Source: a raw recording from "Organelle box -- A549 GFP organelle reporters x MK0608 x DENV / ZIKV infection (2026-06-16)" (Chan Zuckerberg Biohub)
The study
Live human lung adenocarcinoma cells (A549), each well carrying one GFP organelle marker and one mCherry virus reporter, are filmed with or without dengue or Zika virus, and with the replication inhibitor MK-0608 or its solvent DMSO.

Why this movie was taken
It is one of 16 fields of the dengue plus DMSO (vehicle) well with this marker; other wells are uninfected or given 30 µM MK-0608. Fields may overlap and nobody chose this one for what it shows. Top left: GFP-G3BP1, a stress granule marker (maximum projection, perhaps not the whole cell depth). Top right: label-free phase, one plane. Bottom left: mCherry pAL40, a dengue infection sensor. From general knowledge, not the record, such sensors sit on the endoplasmic reticulum and are designed to move into the nucleus when the viral protease cuts them. Bottom right: merge, GFP green, mCherry magenta. Spinning-disk confocal, 0.353 µm per pixel, gamma 0.7, fixed contrast; bright parts may saturate. Four frames, at 0, 6, 12 and 18 h after the first; virus was added a few hours before filming, dose not given. Cells can move, divide or detach unseen between frames. No bleaching, drift or focus correction.

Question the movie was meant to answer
Do the sensor, the G3BP1 signal and the cells change over 18 h in the dengue plus vehicle well, and if so when and in which cells?

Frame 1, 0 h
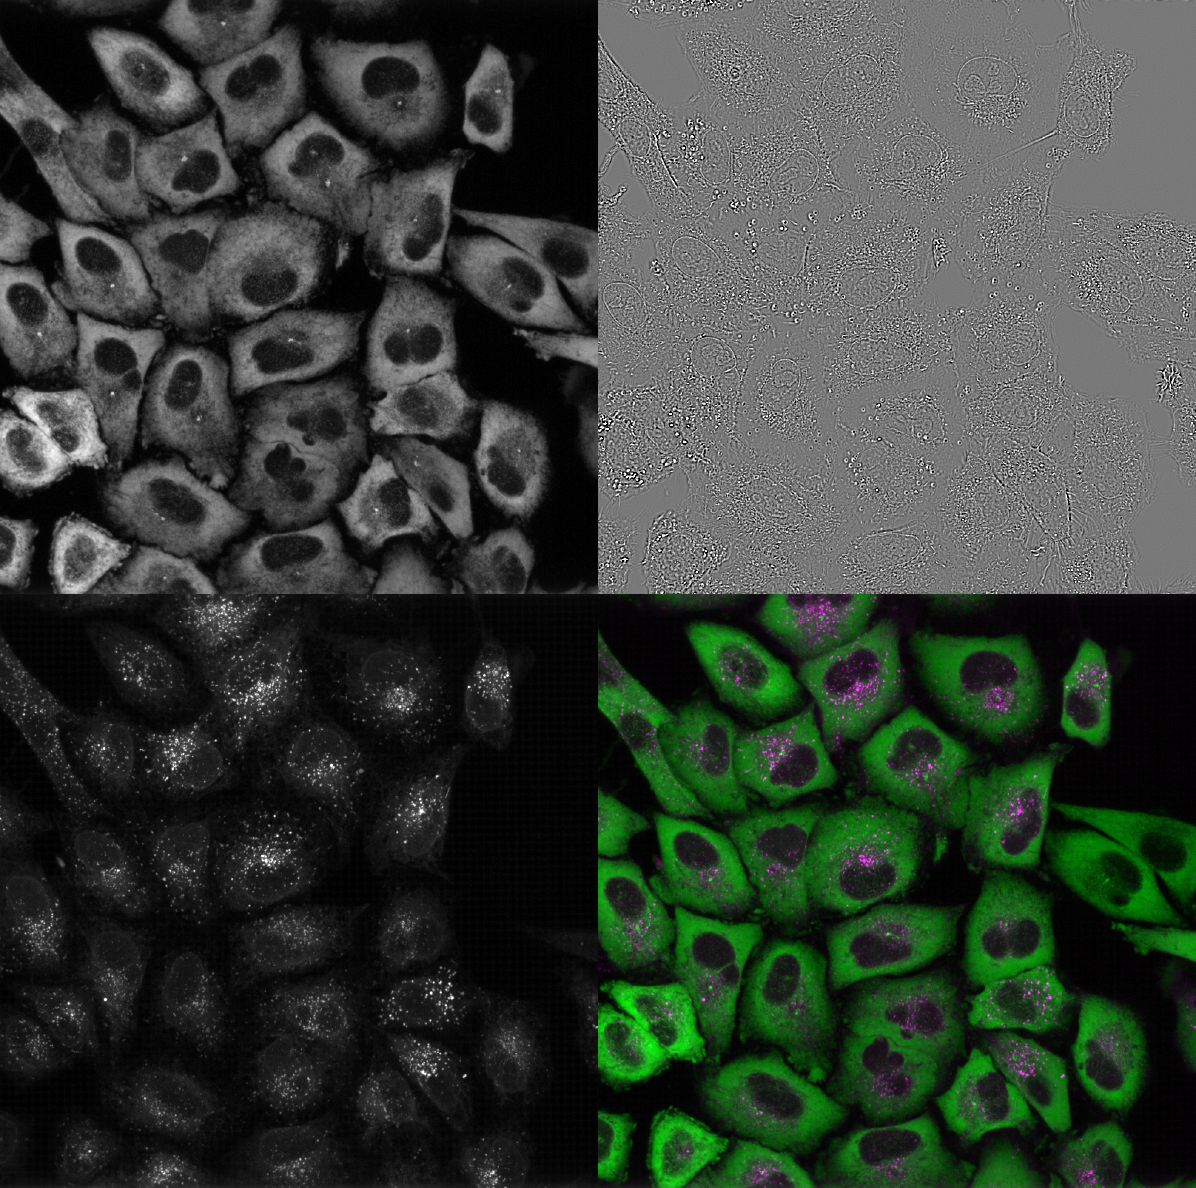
These A549 lung epithelial cells are in the first hours after dengue exposure, and none yet shows clear evidence of viral protease activity or a stress granule response. Dengue delivers a positive-strand RNA that is translated at the endoplasmic reticulum; its NS2B-NS3 protease then cuts the viral polyprotein, and replication follows on remodelled ER membranes. The sensor should exploit that protease, sending mCherry into the nucleus once cut. Here the nuclei remain dark for mCherry, with faint rims around several that fit uncut sensor in the nuclear envelope and ER. The bright perinuclear puncta are probably sensor in lysosomes or aggregates, not sites of infection. A few cells, such as the elongated pair at the sheet's right edge, carry little sensor and could be infected without reporting it.

G3BP1 is an RNA-binding protein that condenses with stalled mRNAs into stress granules when translation initiation is blocked; in other work, flaviviruses often suppress this. It is now spread through the cytoplasm and largely excluded from nuclei. Many cells have just one or two small juxtanuclear dots, perhaps centrosome-associated, unlike the many scattered granules of acute stress. Cells are flat and attached, some with lobed or paired nuclei. Because DMSO leaves replication unblocked, later nuclear mCherry would mark infection progressing.

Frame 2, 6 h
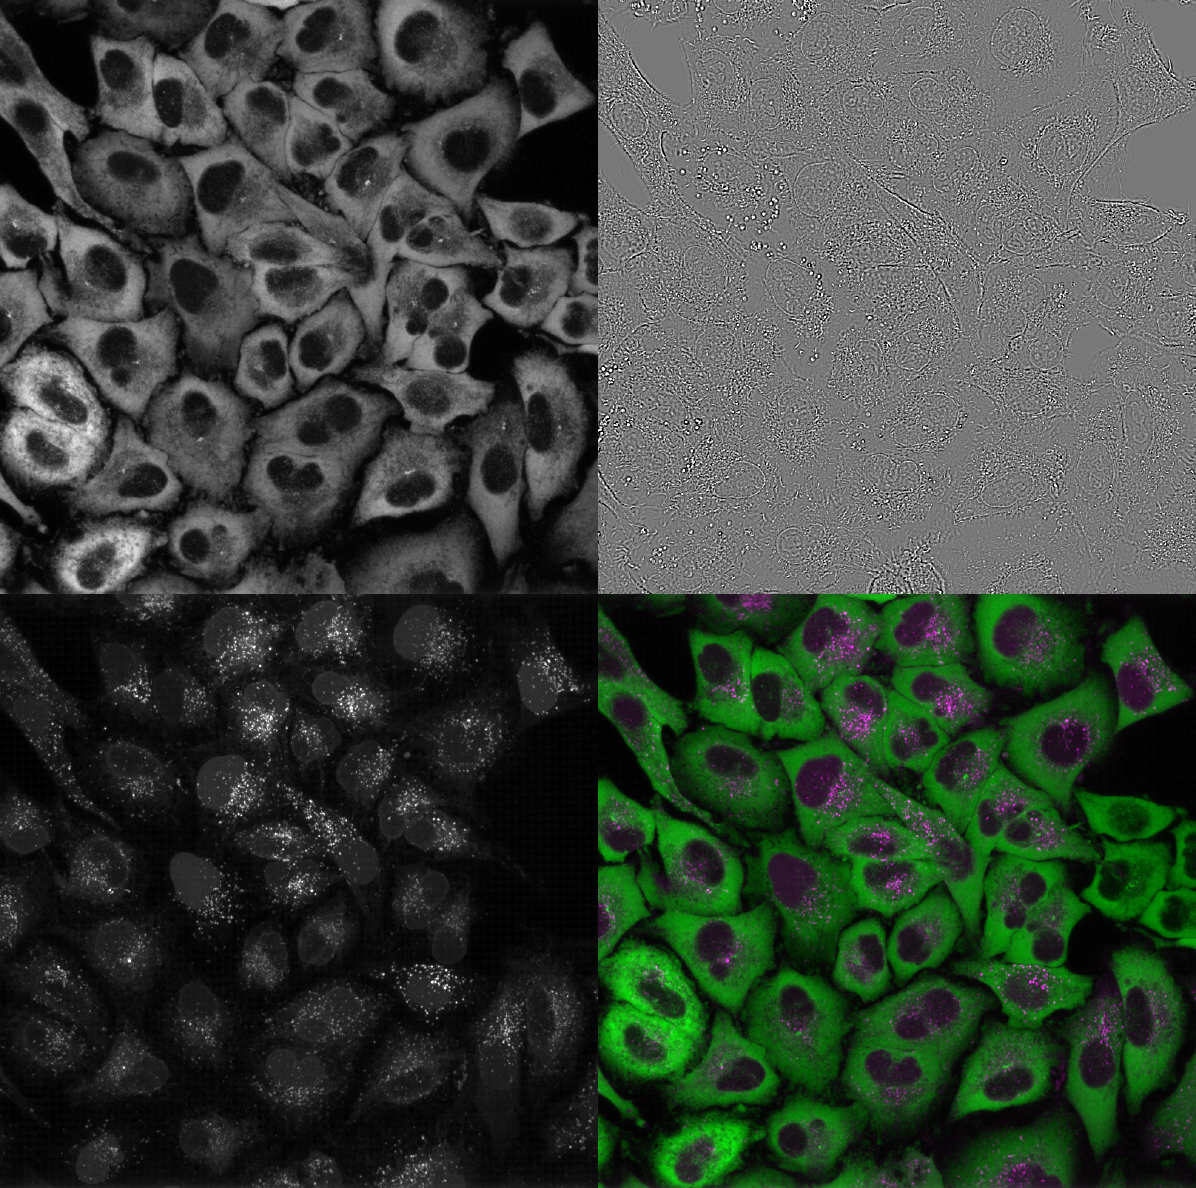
Dengue protease activity has become detectable in many cells during these six hours: mCherry now clearly fills about fifteen nuclei that had only rims and a weak haze at 0 h. Cleavage would free the reporter from its ER anchor for nuclear import, so this fits viral RNA having been translated into active NS2B-NS3. The timing is also plausible, because a similar ER-anchored reporter began entering nuclei about 8 h after dengue infection in other work [PMC9640912], and virus was added here a few hours before filming. The response is uneven. A large cell near the centre and several above it have clearly filled nuclei, while others are dimmer or keep mainly a rim, probably reflecting differences in infection timing, viral protein or sensor level. Background cleavage is an unlikely cause: cells in three uninfected fields keep rimmed, unfilled nuclei over the same interval. The perinuclear puncta occur in those uninfected cells too, so they do not mark infection.

G3BP1 stays diffuse in cells with filled nuclei, with only small juxtanuclear dots and no scattered stress granules, so any infection is not provoking visible condensation at this time point. The cells remain spread and the sheet is more crowded, covering about 87% of the field against 76% at 0 h; close pairs of small cells suggest division, although migration could also contribute.

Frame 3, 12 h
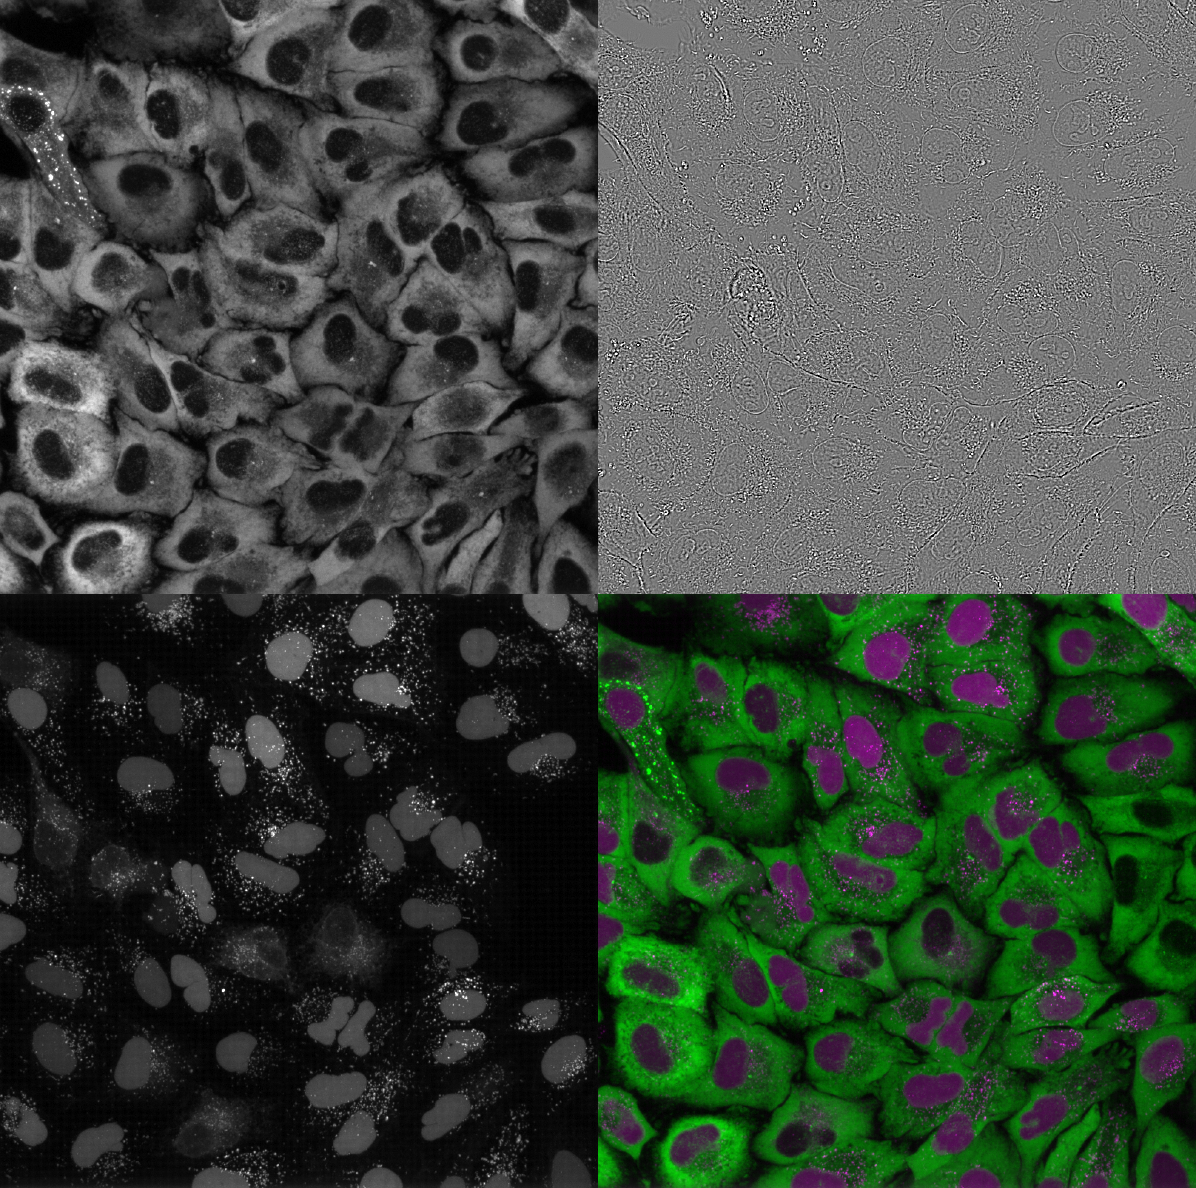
Sensor cleavage has spread through most of the sheet and gone further in each cell: nearly fifty nuclei are now evenly filled with mCherry, brighter than at 6 h, while the haze around them has largely cleared. That fits NS2B-NS3 converting most of the ER-anchored pool as viral protein accumulates. Uninfected cells show no such conversion, and in a dengue field given MK-0608 only about ten nuclei are filled at this time, so most of the signal here probably depends on viral RNA replication. About six cells, including two neighbours near the centre and two near the left edge, keep reticular, rim-like sensor around dark nuclei, so they are probably uninfected or lagging. Three cells near the right edge show almost no mCherry and cannot report either way.

One elongated cell at the left edge of the sheet now has many bright G3BP1 granules throughout its cytoplasm and a filled nucleus, which was already partly filled at 6 h. Its translation initiation has probably been blocked, perhaps through dsRNA-sensing PKR, which drives eIF2α phosphorylation after 12 h of dengue infection in A549 cells [PMC10653888]. Unrelated stress is less likely, because no cell in the uninfected fields forms scattered granules. Most sensor-positive neighbours keep G3BP1 diffuse, consistent with the suppression reported for dengue and Zika [PMC5225315].

The sheet has closed nearly all its gaps, so widespread cell loss is not evident. Left of centre, two adjacent rounded bodies hold diffuse G3BP1 and weak, diffuse sensor, probably a cell finishing division.

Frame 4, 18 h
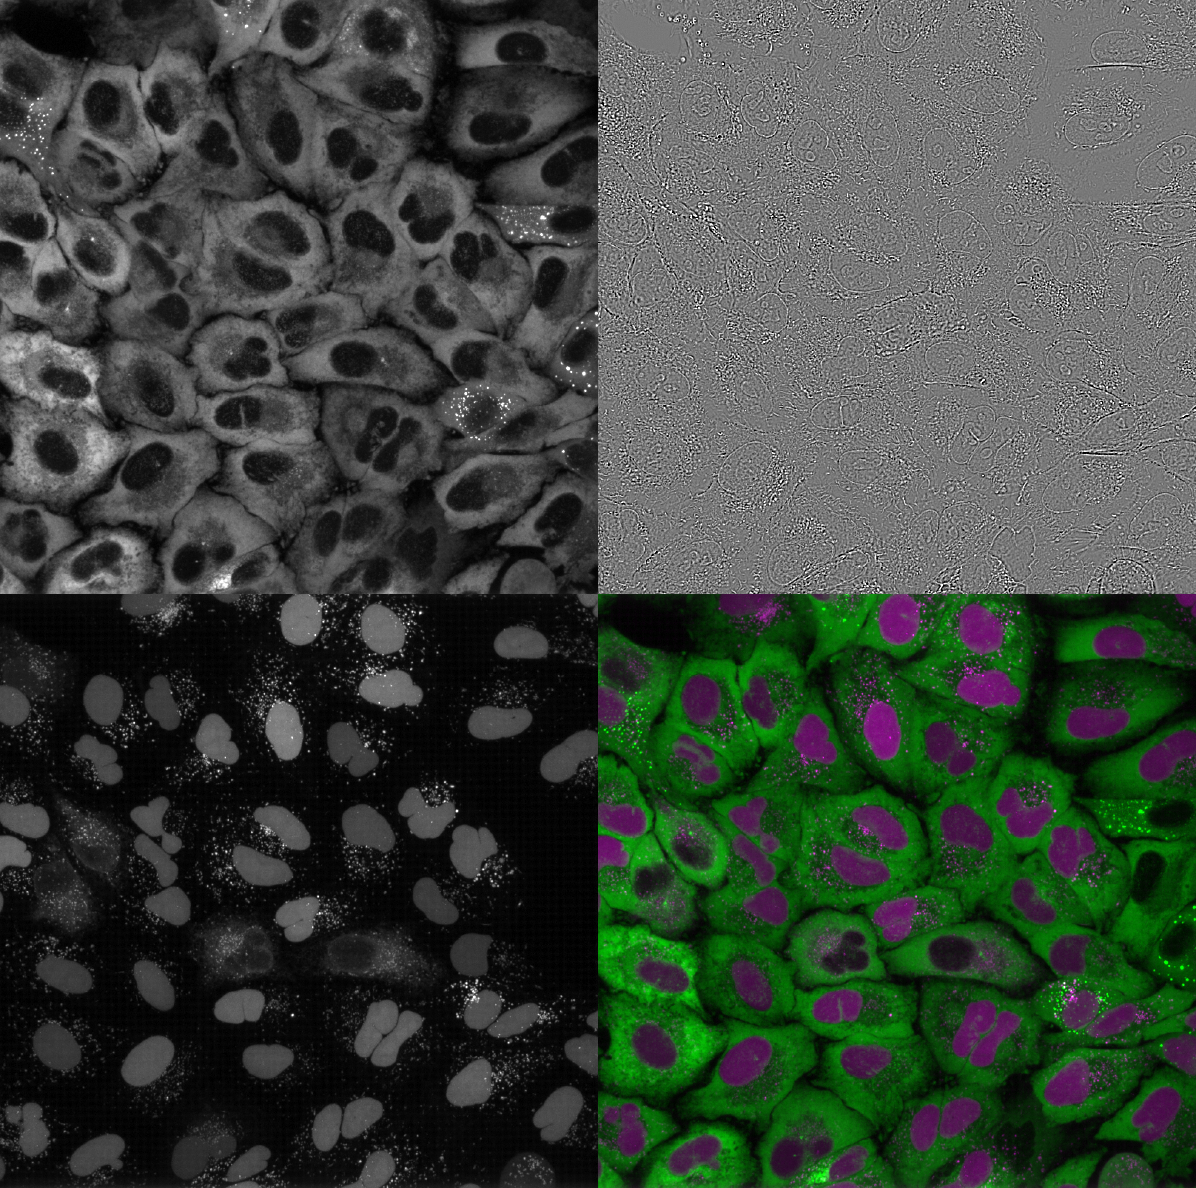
Sensor cleavage has slowed but not stopped: the same number of nuclei are filled as at 12 h, and those that can be matched are about 20% brighter, so NS2B-NS3 has probably already converted most of the available reporter. One cell low in the sheet that held reticular sensor at 12 h now has a dimly filled nucleus, a late responder. The two central neighbours, the two cells near the left edge and one at the upper-left corner still hold reticular sensor around dark nuclei, so they have either escaped infection or lack enough protease.

The main change is in G3BP1, which has now condensed into scattered granules in about six cells rather than one. The left-edge cell, probably the same one, still has granules but is broader. It has a filled nucleus, as do a cell low on the right and two at the top, one with finer granules and one cut by the field edge, so condensation mostly accompanies sensor cleavage. Two more, at the right edge, are sensor-poor and cannot report infection. A second field of this well also gains granular cells between 6 and 18 h, all with filled nuclei, while uninfected cells form none. This favours a response to infection, plausibly late dsRNA sensing through PKR, over unrelated stress.

Most cells with cut sensor keep G3BP1 diffuse and remain attached. Two flat cells with filled nuclei now occupy the place of the rounded pair seen at 12 h, which supports division there. One cell at the lower right has rounded up, with G3BP1 no longer excluded from a nucleus and sensor spread through it, so it is probably mitotic, though it could be dying.

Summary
Dengue RNA is translated at the ER, where the NS2B-NS3 protease cuts the viral polyprotein. If the sensor works as designed, that protease also frees mCherry to enter the nucleus. At 0 h nuclei showed only faint rims and haze of uncut sensor. By 6 h about fifteen were filled. By 12 h nearly fifty were filled more brightly and the ER haze had largely cleared; at 18 h the number was unchanged and matched nuclei were only about 20% brighter. Viral protease activity therefore probably became detectable before 6 h and spread widely by 12 h, although a few cells kept reticular sensor around dark nuclei.

G3BP1 remained diffuse, without scattered granules, through 6 h. It formed scattered granules in one cell at 12 h and about six at 18 h, probably because translation initiation was blocked in those cells. Granules are thus late and rare compared with sensor cleavage. The sheet became more crowded, with at least one probable division, and showed no widespread death.

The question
Yes, both signals change. Nuclear mCherry appears between 0 and 6 h, strengthens by 12 h in most sensor-bearing cells, then slows. Two central neighbours, a left-edge pair and a corner cell still hold uncut sensor at 18 h, while one low cell converts between 12 and 18 h. G3BP1 granules appear between 6 and 12 h in one left-edge cell and between 12 and 18 h in several others. Four of about six granular cells at 18 h have filled nuclei; two are too sensor-poor to report. Cells crowd together and mostly stay attached.

The comparison fields tie these changes to infection. Cells in three uninfected fields keep rimmed nuclei and diffuse G3BP1 for 18 h. In one dengue field given MK-0608, filled nuclei are absent until 12 h, when there are about ten, and about twenty by 18 h, so blocking replication delays cleavage rather than abolishing it. That field starts with fewer cells, so its size of effect is uncertain. Six-hour gaps still blur timing and cell identity.

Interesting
Four of the five cells with uncut sensor at 18 h sit in adjacent pairs. They could be sisters sharing a resistant state, or chance neighbours. Confidence is low with two pairs; lineage tracking at short intervals, followed by viral RNA or NS3 staining, would test this.

Granules follow cleaved sensor but come hours later. In a second field of this well every granular cell has a filled nucleus, so the two sensor-poor granular cells here were probably infected without reporting it; sensor-poor uninfected cells keep G3BP1 diffuse. The delay fits PKR-dependent eIF2α phosphorylation, which rises after 12 h and peaks at 24 h in dengue-infected A549 cells [PMC10653888]. I am fairly confident of the link to infection, not of PKR. Scoring all 16 fields and staining for dsRNA and phospho-eIF2α would help.

The cells with most G3BP1, at the lower left, keep it largely diffuse from 6 to 18 h although their nuclei fill. Abundance alone therefore seems insufficient for condensation; dengue may also suppress it, as it attenuates arsenite-induced granules in Huh7 cells [PMC5225315]. I am fairly confident of the pattern but not of suppression. Arsenite challenge of infected and uninfected cells here, matched for G3BP1 level, would separate these.

